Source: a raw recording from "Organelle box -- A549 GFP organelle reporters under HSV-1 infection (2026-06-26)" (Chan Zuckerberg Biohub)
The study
Live A549 human lung adenocarcinoma cells, each well carrying one GFP-tagged organelle marker, are left uninfected or given mCherry-tagged herpes simplex virus 1 (HSV-1) at MOI 3 and imaged on a spinning-disk confocal.

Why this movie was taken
It is one of 32 infected fields (wells B5, C5) with this marker; 9 uninfected fields (well A5) are the control. The collection follows organelle markers with and without infection; this field was not chosen for what it shows. Top left: GFP-tagged G3BP1 (stress-granule marker), maximum projection that may not span the cells' whole depth. Top right: label-free phase, one plane. Bottom left: viral mCherry, which fills infected cells, one plane. Bottom right: Hoechst (DNA), one plane. Seven frames, at 0, 3, 6, 9, 12, 15 and 18 h after virus was added; 0.352 µm per pixel. Fluorescence is reduced in size, gamma 0.7, fixed contrast; the brightest parts can saturate. Bleaching, drift and focus are uncorrected. Cells can move, divide or detach unseen between frames, and fields of one well may overlap.

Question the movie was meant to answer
Do the G3BP1 signal, cell shape, viral mCherry and DNA staining change over 18 h after virus is added, and if so when and in which cells?

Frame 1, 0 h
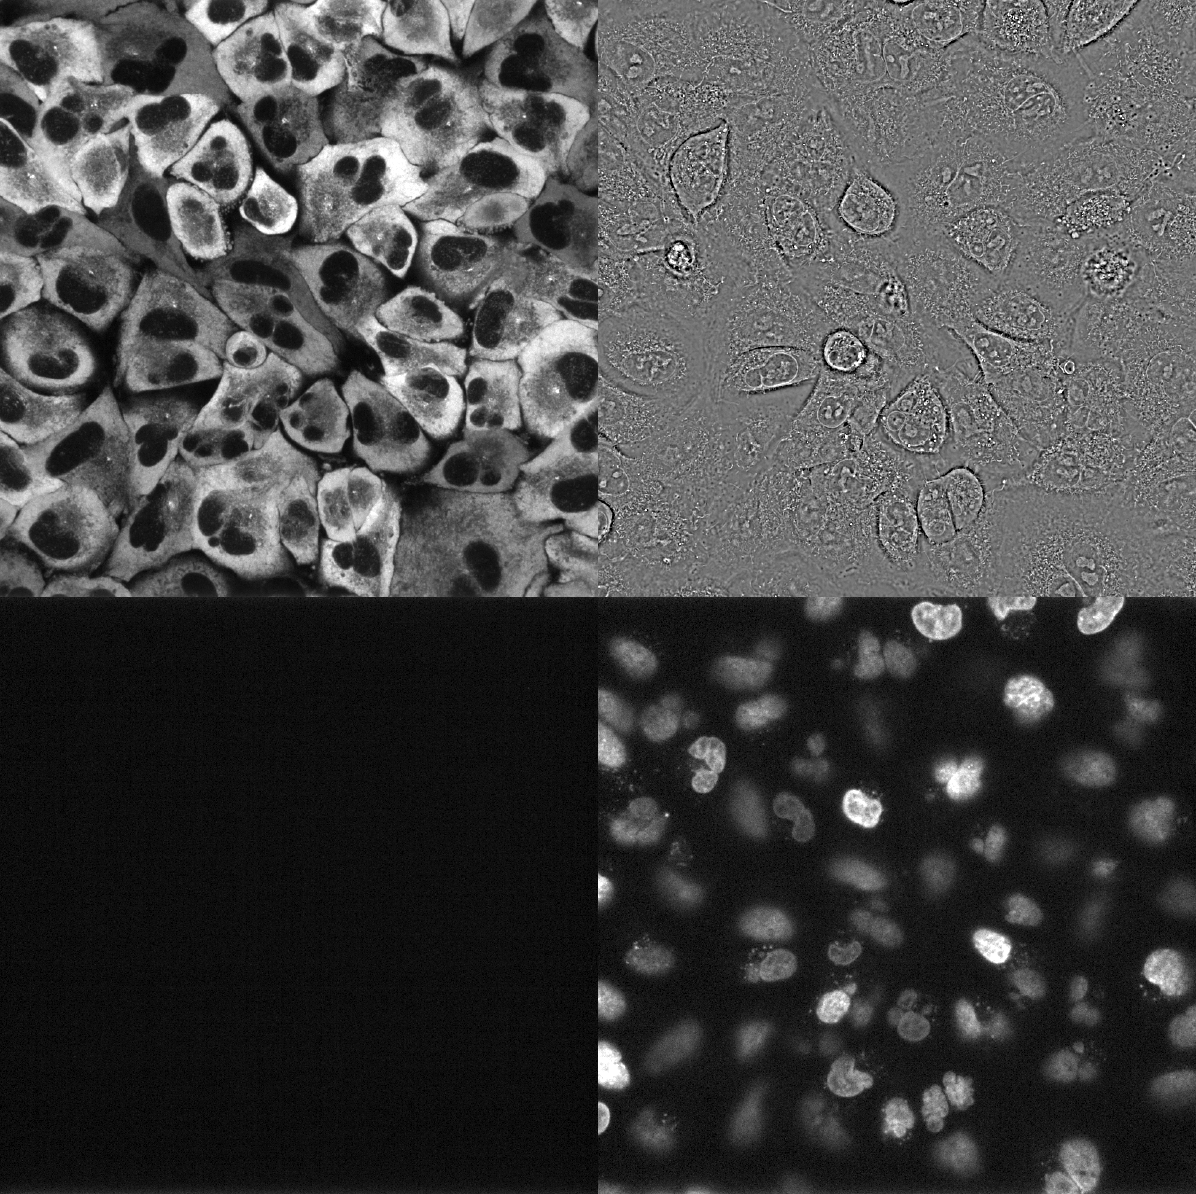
These A549 lung carcinoma cells report on their translation machinery through G3BP1, an RNA-binding protein that stays dispersed in the cytosol while ribosomes are busy. When stress kinases such as PKR phosphorylate eIF2α and initiation stalls, mRNAs released from polysomes normally give G3BP1 a scaffold on which to condense into stress granules. HSV-1 replicates in the nucleus and produces double-stranded RNA that can activate PKR. In other work, viral ICP34.5, Us11 and the RNase vhs counter that response, so granules may form, stay suppressed or appear only briefly. The experiment tests which happens, and whether it follows viral gene expression, seen as mCherry.

At 0 h the cells look unstressed by this measure: G3BP1 fills the cytoplasm smoothly and is excluded from nuclei, with only sparse small specks that do not resemble a widespread granule response. Its level differs between neighbours, probably through unequal expression and cell thickness. No mCherry is detectable, as expected before viral genes are expressed. The layer is nearly confluent and mostly flat, with a few rounded cells. Many cells already carry lobed or multiple nuclei, some with micronucleus-like fragments, so irregular nuclei later cannot by themselves be blamed on the virus.

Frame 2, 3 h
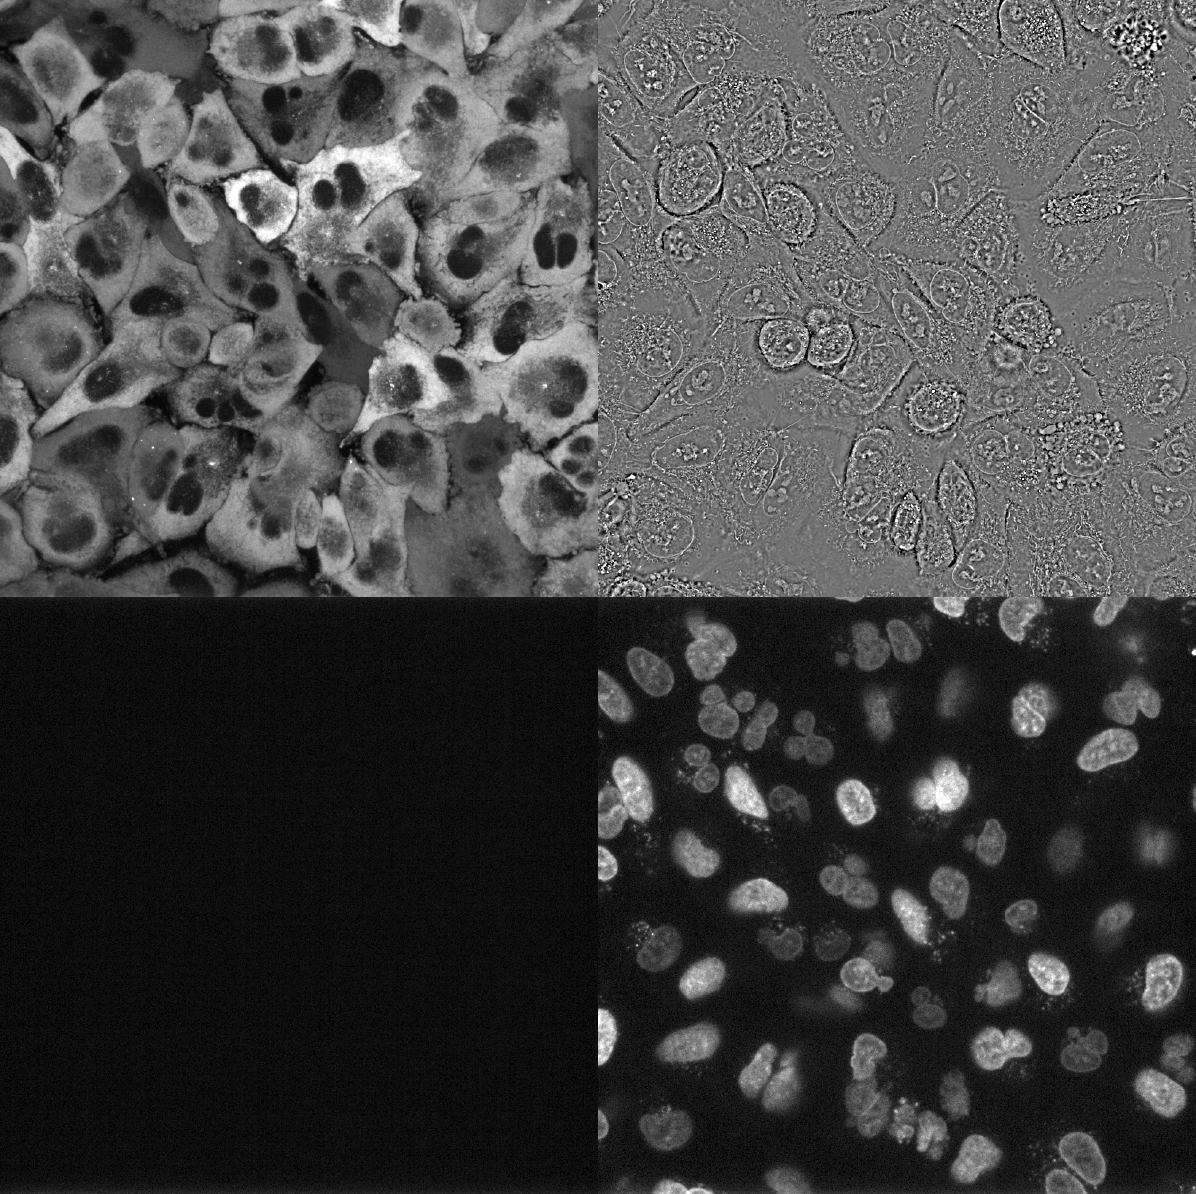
By 3 h the cells have mounted no widespread stress-granule response: G3BP1 remains dispersed through the cytoplasm, with bright specks in only a few cells, such as a cluster beside one multilobed nucleus. These could be small granules or other G3BP1 aggregates. Similar specks existed at 0 h, so they cannot be tied to infection. Most cells therefore show no sign of the bulk polysome release that would drive G3BP1 to condense.

Viral mCherry is still undetectable. In other work, HSV-1 capsids reach the nucleus and immediate-early genes switch on within the first hours, so infection may be under way before enough mCherry has accumulated and matured; its absence does not identify uninfected cells.

The cells have shifted and reshaped, several now compact or rounded and others with scalloped edges, suggesting changes in adhesion or contractility. Uninfected cells of the same line, though plated more sparsely, stay flat over these 3 h, so ordinary motility is an unlikely explanation; an early response to the virus or to adding it is more probable. Paler nuclear silhouettes probably reflect cytoplasm projected over nuclei as cells thicken rather than G3BP1 import, and sharper DNA texture a different focus.

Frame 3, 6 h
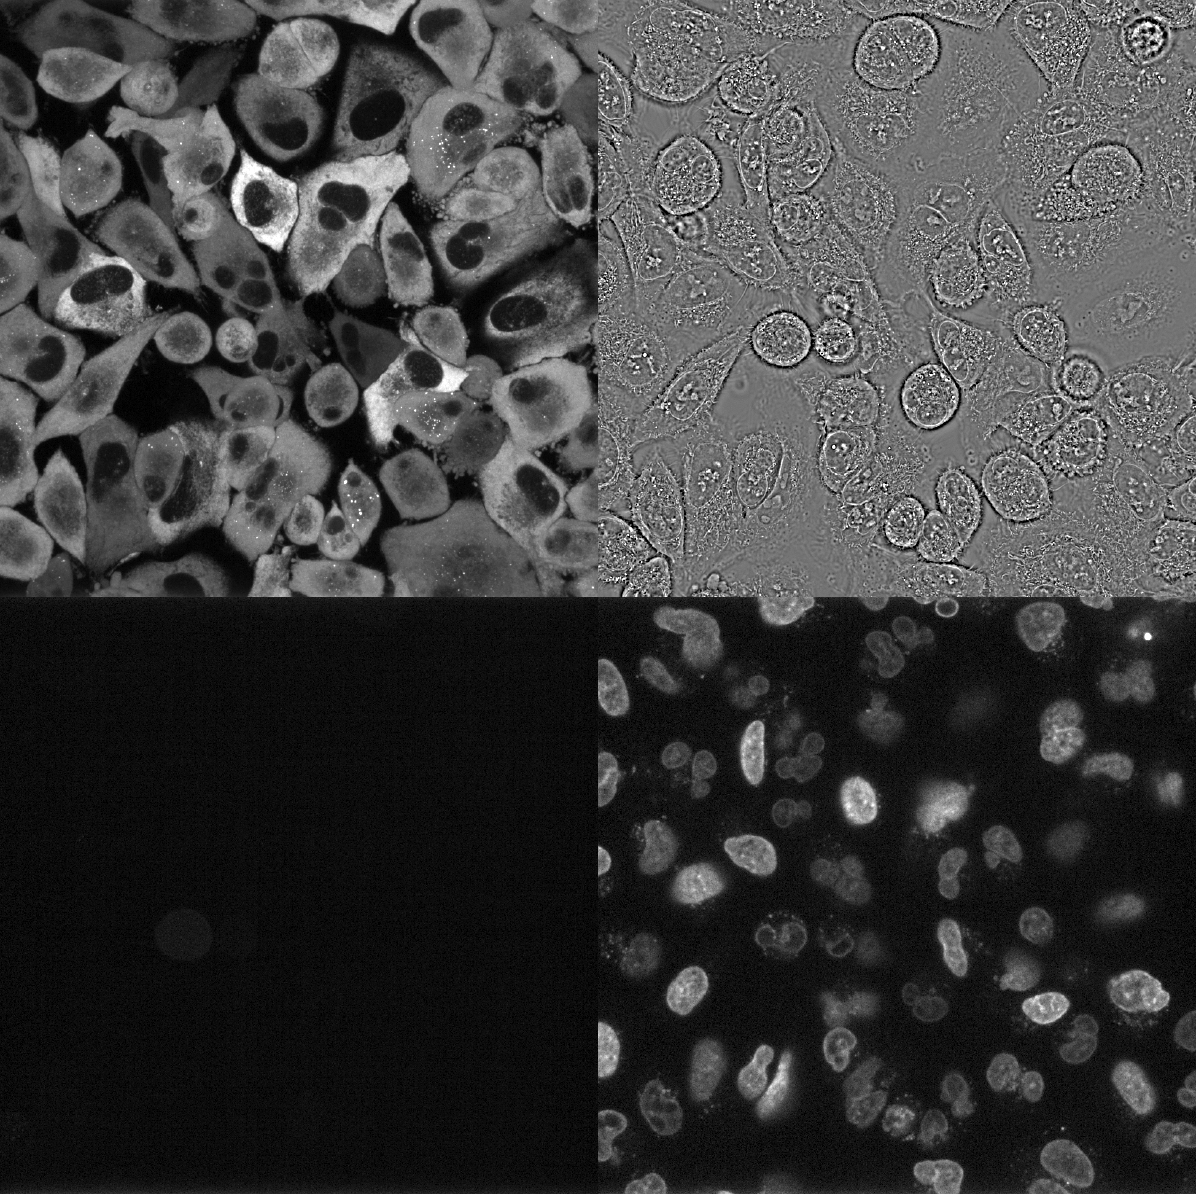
A minority of cells now appear to condense G3BP1 into stress-granule-like bodies. Several contain many discrete bright cytoplasmic foci, far more than the isolated specks seen earlier, and the very large flat cell has a loose group of small ones around its nucleus; most neighbours keep G3BP1 dispersed. Uninfected cells show no such clusters at 6 h, which ties them to infection. In the granule-bearing cells, translation initiation has probably stalled, perhaps through PKR sensing viral RNA, although this marker cannot identify the trigger.

Viral gene expression has just become detectable: one rounded cell carries clear though faint mCherry, and the round cell touching it is only just above background. G3BP1 stays mostly diffuse in the brighter one, whereas the cells richest in foci lack visible mCherry. That fits viral suppression of granules once infection advances, but one clear case cannot establish it. The granule-bearing cells could be at an earlier stage, abortively infected or uninfected.

Many cells have retracted and become compact, opening gaps in the layer, which suggests weaker adhesion or greater contractility. This pair was already round at 3 h, so rounding preceded detectable reporter. The brighter cell's nucleus is now partly hollow, with DNA in rims and clumps, as expected if viral replication compartments are displacing chromatin; most other nuclei, many irregular from the start, show no new pattern.

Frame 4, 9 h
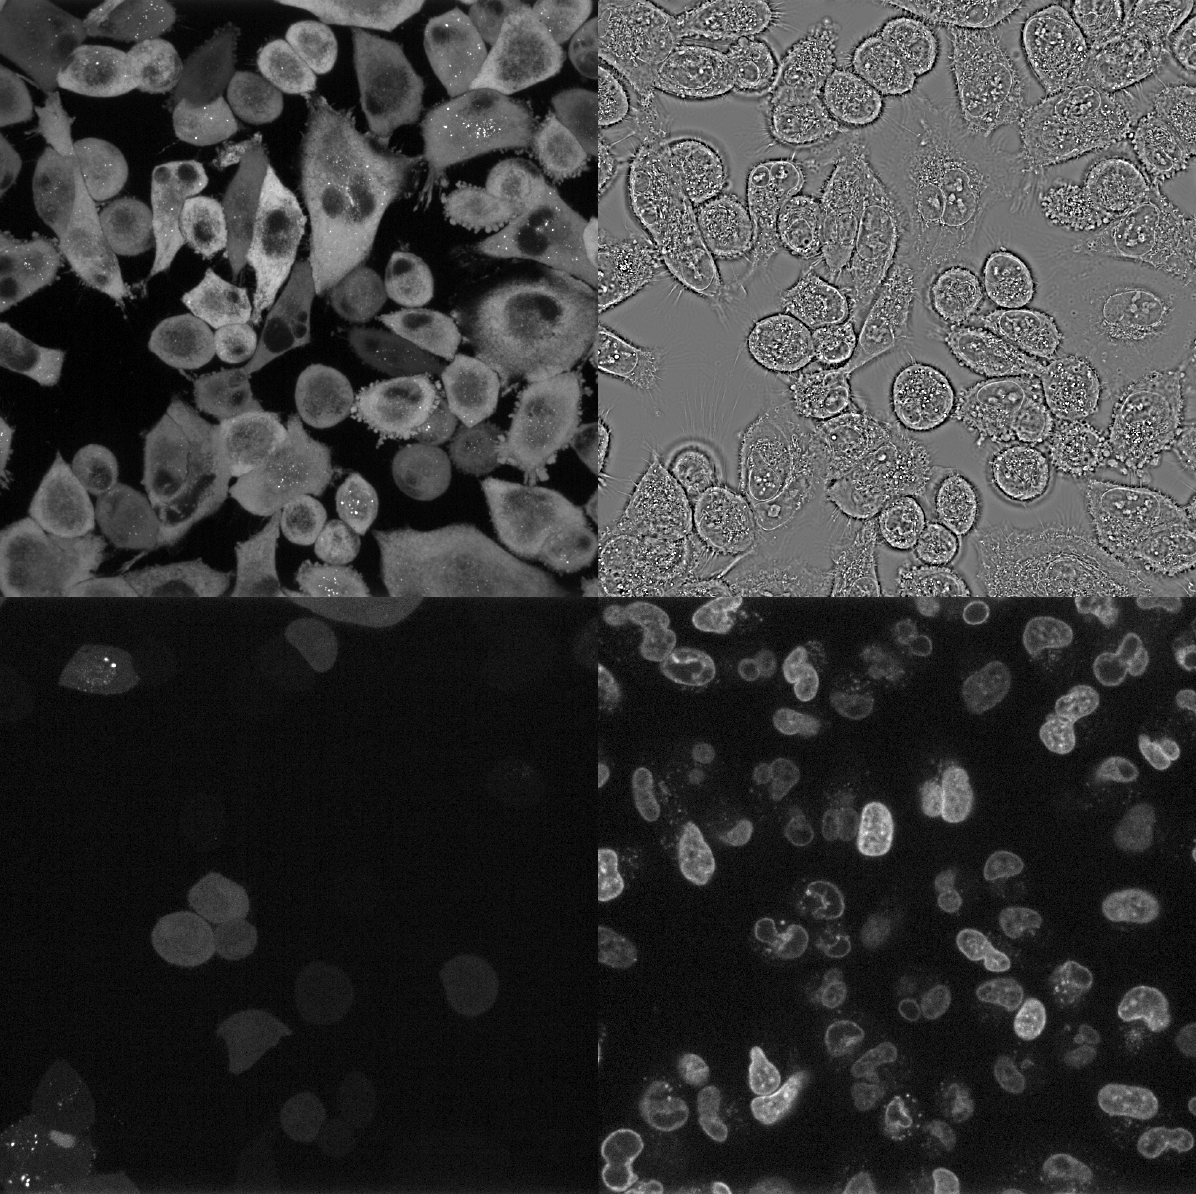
HSV-1 gene expression has risen from one clearly positive cell to about twenty, roughly half of them bright, and it appears to remodel their nuclei. The first positive cell is brighter, its faint round neighbour has followed, and a third adjoining cell is newly positive. Several mCherry cells have hollow nuclei with DNA at the rim. Viral replication compartments probably push host chromatin outward; in other cell types chromatin moves to the nuclear edge as these compartments enlarge, from about 4 h in Vero and after 7.5 h in B cells (PMC6832731).

Most mCherry-positive cells keep G3BP1 dispersed, and dense groups of foci lie mainly in cells with little or no reporter, as expected if viral proteins restrain granule assembly, although flat cells also reveal foci more easily than round ones. The link is not absolute: one cell has kept its large foci since 6 h and now shows faint mCherry, so condensates can coexist with viral expression.

Much of the layer has retracted, leaving wide gaps, thin retraction fibres and blebbed edges, which suggests lost adhesion and cortical contraction. Cells without detectable mCherry retract too. Uninfected layers keep spreading over the same hours, so culture or imaging stress alone is an unlikely cause; early infection below the detection limit, or signals from infected neighbours, remain possible.

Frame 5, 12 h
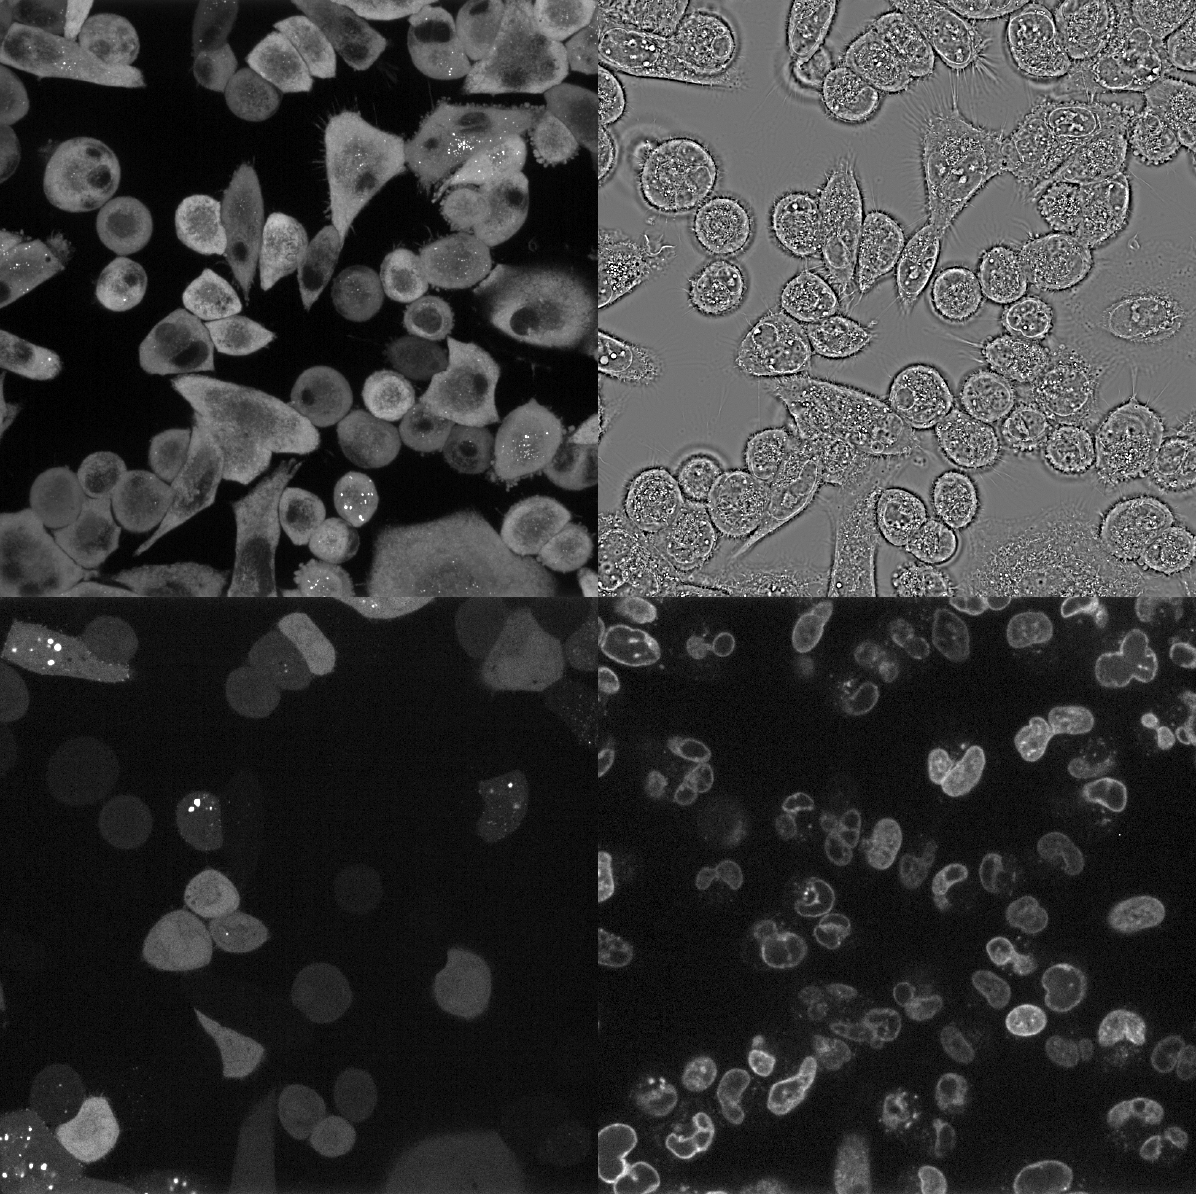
HSV-1 gene expression now spreads and intensifies: about twice as many cells carry clear mCherry as at 9 h, more than half of those in view, and the adjoining trio is brighter. Positives include rounded and still-spread cells, even a very large flat one that was barely detectable at 9 h, so rounding does not strictly track reporter level. Staggered entry into viral expression, which varies by more than 3 h between cells under common infection protocols (PMC5671993), or secondary spread could both explain this.

Nuclear remodelling advances too. One compact polygonal mCherry-positive cell whose DNA was patchy and speckled at 9 h now has an enlarged, hollow nucleus with a DNA rim, consistent with growing replication compartments pushing chromatin outward.

G3BP1 remains dispersed in most mCherry-positive cells. The small cell with large foci since 6 h keeps them as its mCherry rises, arguing against simple dissolution by viral expression; several other foci-bearing cells still lack clear mCherry. Bright mCherry puncta in some cells have no matching G3BP1 foci; they may be protein aggregates or lysosomal accumulations.

Many cells are now smooth and round, with fewer blebbed margins, while a few remain elongated. Rounding is not one-way: the first cell to express mCherry, round from 3 to 9 h, has spread again into an angular outline while its reporter brightened.

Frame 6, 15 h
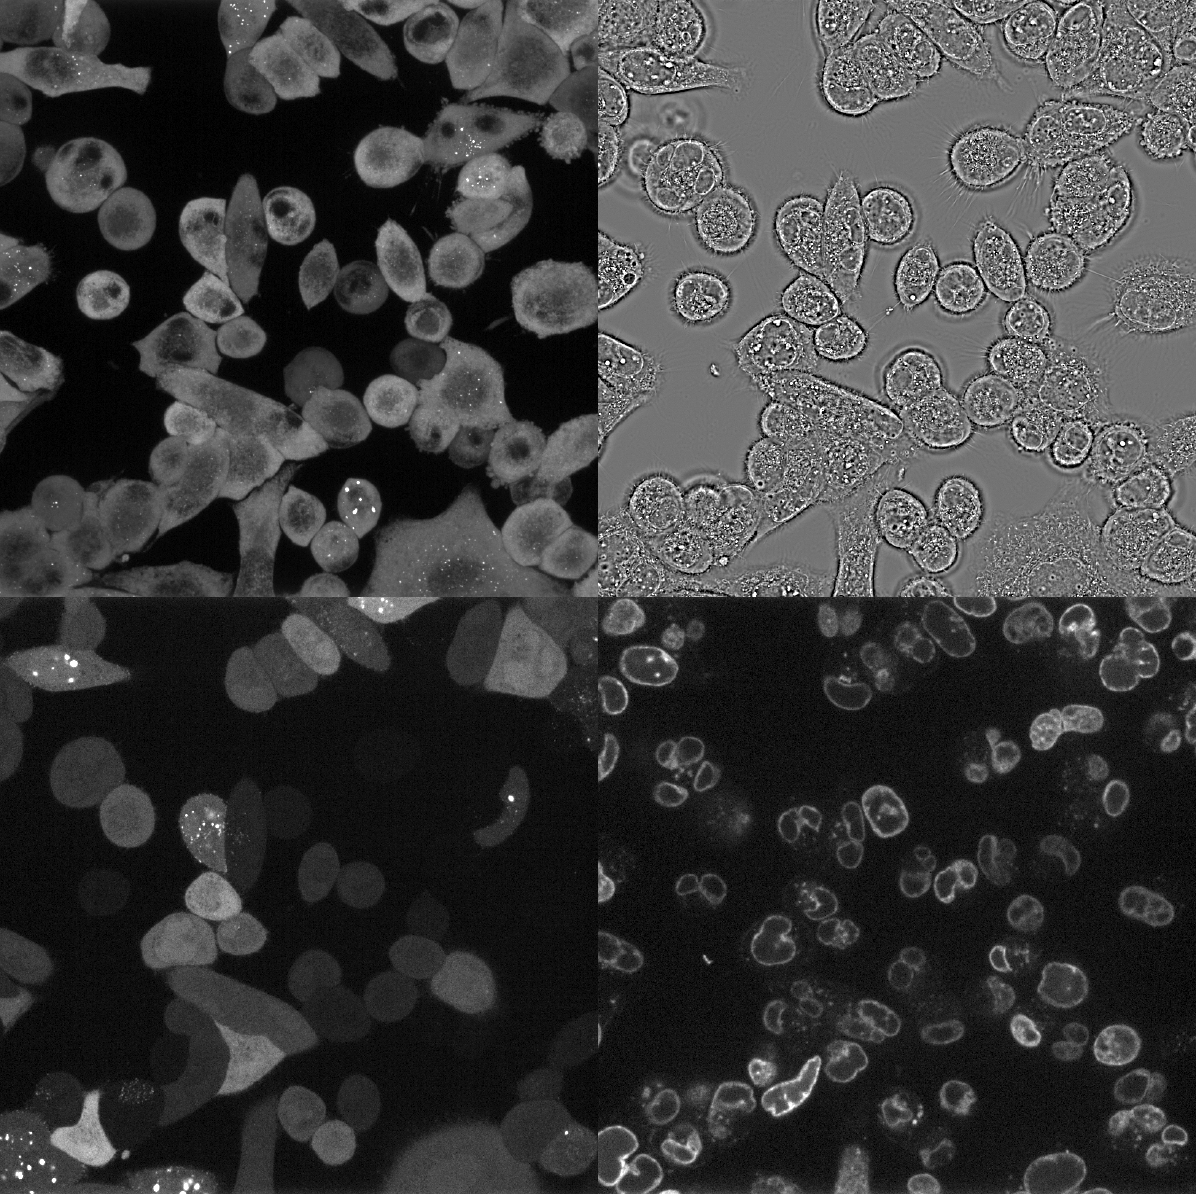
HSV-1 gene expression now extends to most cells in view, roughly three quarters or more: many that were dark or barely detectable at 12 h carry mCherry, and earlier positives such as the large round cell and its neighbour are brighter. Cells are probably entering viral expression at different times, although secondary spread remains possible.

Chromatin remodelling can accompany very weak reporter. One cell that rounded over this interval has only faint mCherry, yet its evenly filled nucleus now has a DNA rim and internal clumps, probably reflecting expanding replication compartments. A flat cell that contracted over the same interval has no visible mCherry at all, yet its nucleus has also opened into DNA-poor patches. Low mCherry therefore does not mean early or absent infection.

G3BP1 is still mostly dispersed, but the very large flat mCherry-positive cell, which had a loose group of foci at 6 h and few since, now has about thirty around its nucleus, and another positive cell has gained a scattered few. This weakens the idea that viral expression uniformly prevents condensation, though translation arrest is unproven. Dense foci nevertheless remain several-fold rarer across mCherry-positive cells than across the shrinking minority of dark ones. The small cell retains its large foci.

